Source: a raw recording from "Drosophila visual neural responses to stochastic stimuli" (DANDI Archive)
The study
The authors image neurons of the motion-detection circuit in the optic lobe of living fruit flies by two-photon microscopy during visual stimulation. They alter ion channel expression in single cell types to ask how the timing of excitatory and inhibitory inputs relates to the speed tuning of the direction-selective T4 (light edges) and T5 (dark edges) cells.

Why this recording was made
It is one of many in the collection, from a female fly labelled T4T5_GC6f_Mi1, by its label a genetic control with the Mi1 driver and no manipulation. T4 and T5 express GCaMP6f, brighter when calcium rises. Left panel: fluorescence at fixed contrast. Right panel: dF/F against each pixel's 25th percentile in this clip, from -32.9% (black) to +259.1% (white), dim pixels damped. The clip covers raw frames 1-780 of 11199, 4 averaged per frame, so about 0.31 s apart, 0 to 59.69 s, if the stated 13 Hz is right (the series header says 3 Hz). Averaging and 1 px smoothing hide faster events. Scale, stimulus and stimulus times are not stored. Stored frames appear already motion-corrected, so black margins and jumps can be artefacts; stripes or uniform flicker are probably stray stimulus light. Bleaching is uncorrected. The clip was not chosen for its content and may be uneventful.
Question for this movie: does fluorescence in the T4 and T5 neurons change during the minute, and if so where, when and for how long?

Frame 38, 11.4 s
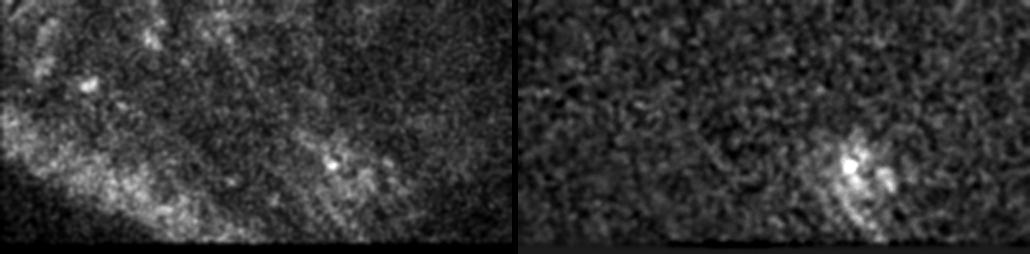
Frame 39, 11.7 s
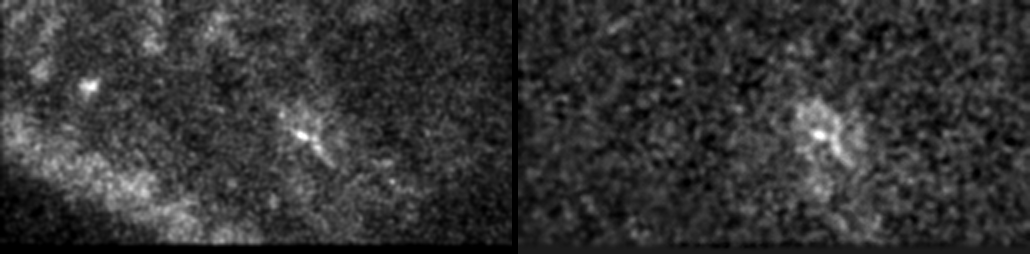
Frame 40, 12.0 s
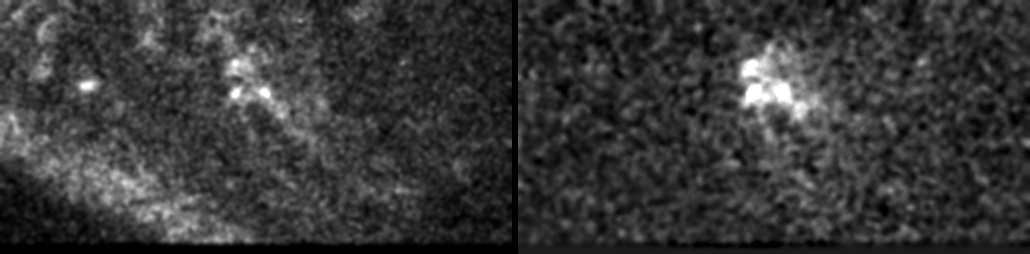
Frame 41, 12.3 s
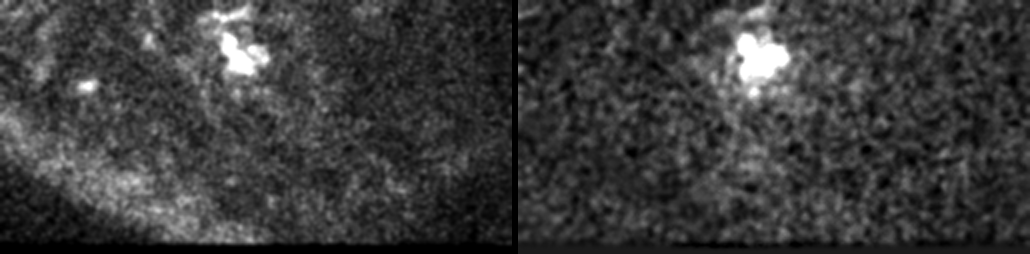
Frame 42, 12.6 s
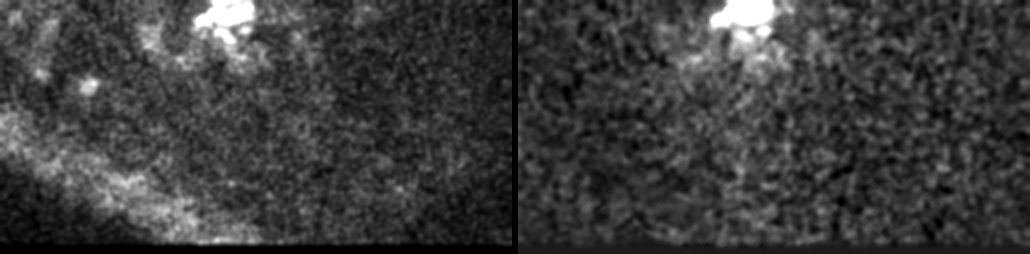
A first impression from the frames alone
Two side-by-side tracks, one per motion direction, each used by both the background-light-rise and background-light-fall sweep. Seen: the first sweep (11.4 to 12.9 s) runs toward the field edge along one line. The third (33.8 to 35.1 s) runs inward along a roughly parallel line, displaced sideways away from the isolated bright spot. The second sweep's swellings at 23.7 s lie almost where the 11.7 s hot spot lay, and its last group (per the notes 24.6 s, remnant at 25.5 s) lies close to the 12.6 to 12.9 s cluster. By the notes, the fourth sweep follows the third's path. Known: T4 and T5 cells of the same preferred direction end in the same lobula plate layer. Inference: the tracks may be two neighbouring lobula plate layers with opposite preferred directions, each holding T4 and T5 terminals. This revises the earlier note that sweep two used mostly different neurites: single swellings may differ, but the track appears shared.

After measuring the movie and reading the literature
Opposite sweeps light two neighbouring tracks of endings
In this fly, two sweeps of activity that travel opposite ways while the scene brightens light up separate side-by-side tracks of motion-sensing nerve endings, and the weaker sweeps seen while it darkens reuse those tracks only in part, broadly as the known layered direction map of the fly brain predicts.

What could not be tested comes first. There is no stimulus log, no layer or cell-type label, and one full cycle. That the tracks are lobula plate layers, and that light-rise sweeps are T4 and light-fall sweeps T5, is inference.

T4 and T5 endings fill four layers of the lobula plate, one per direction of motion. The first reader proposed that two parallel tracks here are two such layers, each used by light-rise and light-fall sweeps.

The two light-rise tracks are real. Sweep 1 (frames 37-44) travels from lower right to the upper edge; sweep 3 (111-116) travels back along a nearly parallel path, farther from the dense band in 8 of 9 height bands, by 19-37 native pixels. The maps match only after a 30-pixel sideways shift, at three thresholds and, within 3 pixels, in both halves of the field. Sweep 1's repeat returns to the same place within 1 pixel, quiet windows are empty, and drift is under a pixel. Averaging and indicator lag could blur a patch along its path but not move it sideways.

Sharing of the tracks is only partly seen. Sweep 2's upper and middle groups lie on or near track 1, but its first and brightest group lies between the tracks or beyond track 3, and below mid-field it resembles track 3 more. Sweep 4 follows track 3, with 66 of 71 pixels on it, but is very faint.

Other movies divide. Displaced rise tracks appear in 3 of 6 movies counting this one (main, 425, 027). Sharing by rise and fall sweeps is clear in 1 of 6: in 027 same-direction sweeps align within 5 pixels and opposite ones need 29-37, though row-by-row positions there lose the offset in the lower bands. In 425 the fall sweeps light several strips. In 554, a control, the opposite rise sweeps match without any shift, which goes against a general rule. 454 is disturbed by motion and 316 is nearly silent.

The best explanation remains two adjacent layers with opposite preferred directions, about 80% for this movie; shared T4 and T5 endings on both tracks, about 65%. An oblique cut through different columns of one layer is less likely, because the offset lies across the direction of travel. Wider recruitment by dark edges is possible but not established.

The layered map is published; the nearest paper opened is a review stating it, with T4 and T5 edge selectivity (PMC7069908). The source paper could not be opened. Nothing new is established.

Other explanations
(a) Two sets of columns in one layer, or an oblique cut (about 12%). For: no layer label; 554 lacks the split. Against: the offset is across the direction of travel and similar in both halves (30, 27 px).
(b) ON and OFF of one direction on different strips, or dark edges recruiting further layers (about 35%, compatible with the two-layer reading). For: sweep 2's brightest group; in 425, sweeps 2 and 4 light several strips and s1-s2 best match is 52 px. Against: 027, and sweep 4 and the upper part of sweep 2 in main.
(c) Registration jump or brain motion (under 1%). Against: drift within 0.8 px; repeat of sweep 1 at 0-1 px.
(d) Stray stimulus light (under 1%). Against: moving local swellings up to about 600 raw units, tissue-free corners change by 20-30.
(e) Averaging, projection or excerpting. Four-frame averaging and GCaMP lag can shift a patch along its path, not 30 px sideways, and cannot make quiet windows look like this (0 px above Z 8). Maximum projection adds noise but not the offset, which is visible in single frames. Excerpting could matter: one cycle cannot show whether sweep 2's stray group or sweep 4's weakness is typical.

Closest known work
Nearest: PMC7069908 (opened): review of the four-layer T4/T5 calcium map, T4 ON-edge and T5 OFF-edge selectivity, and adjacent layers with opposite directions. Same organization; it rests on known stimuli and separate T4 and T5 lines, which this clip lacks.
PMC5582866 (opened): T4 and T5 of one preferred direction project to the same one of four layers (citing Maisak et al. 2013).
PMC5047565 (opened passages): T4/T5 terminals imaged with gratings; each cardinal direction activates its own sublayer. No ON/OFF split.
PMC13211874 (opened passages): ON and OFF edges in four directions used to select T4/T5 terminals by layer.
PMC8371135 (opened, search words not matched): not used.
Left as new: nothing established.

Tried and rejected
Drift, stray light and noise as causes. One shared track for all of sweep 2: rejected. A general pattern over all six movies: rejected, 554 goes against it and 454 and 316 do not test it. In 425, s1-s5 matched at 55 px and not at 0, but only two of that repeat's frames-worth of signal (226 px) were available, so repeatability there is unproven; it was 0-2 px in main, 027, 554 and 454. My first submission gave the offset as 42-73 display px in all bands and 85-90% confidence; the range is 38-73 in 8 of 9 bands and the confidence is lowered.

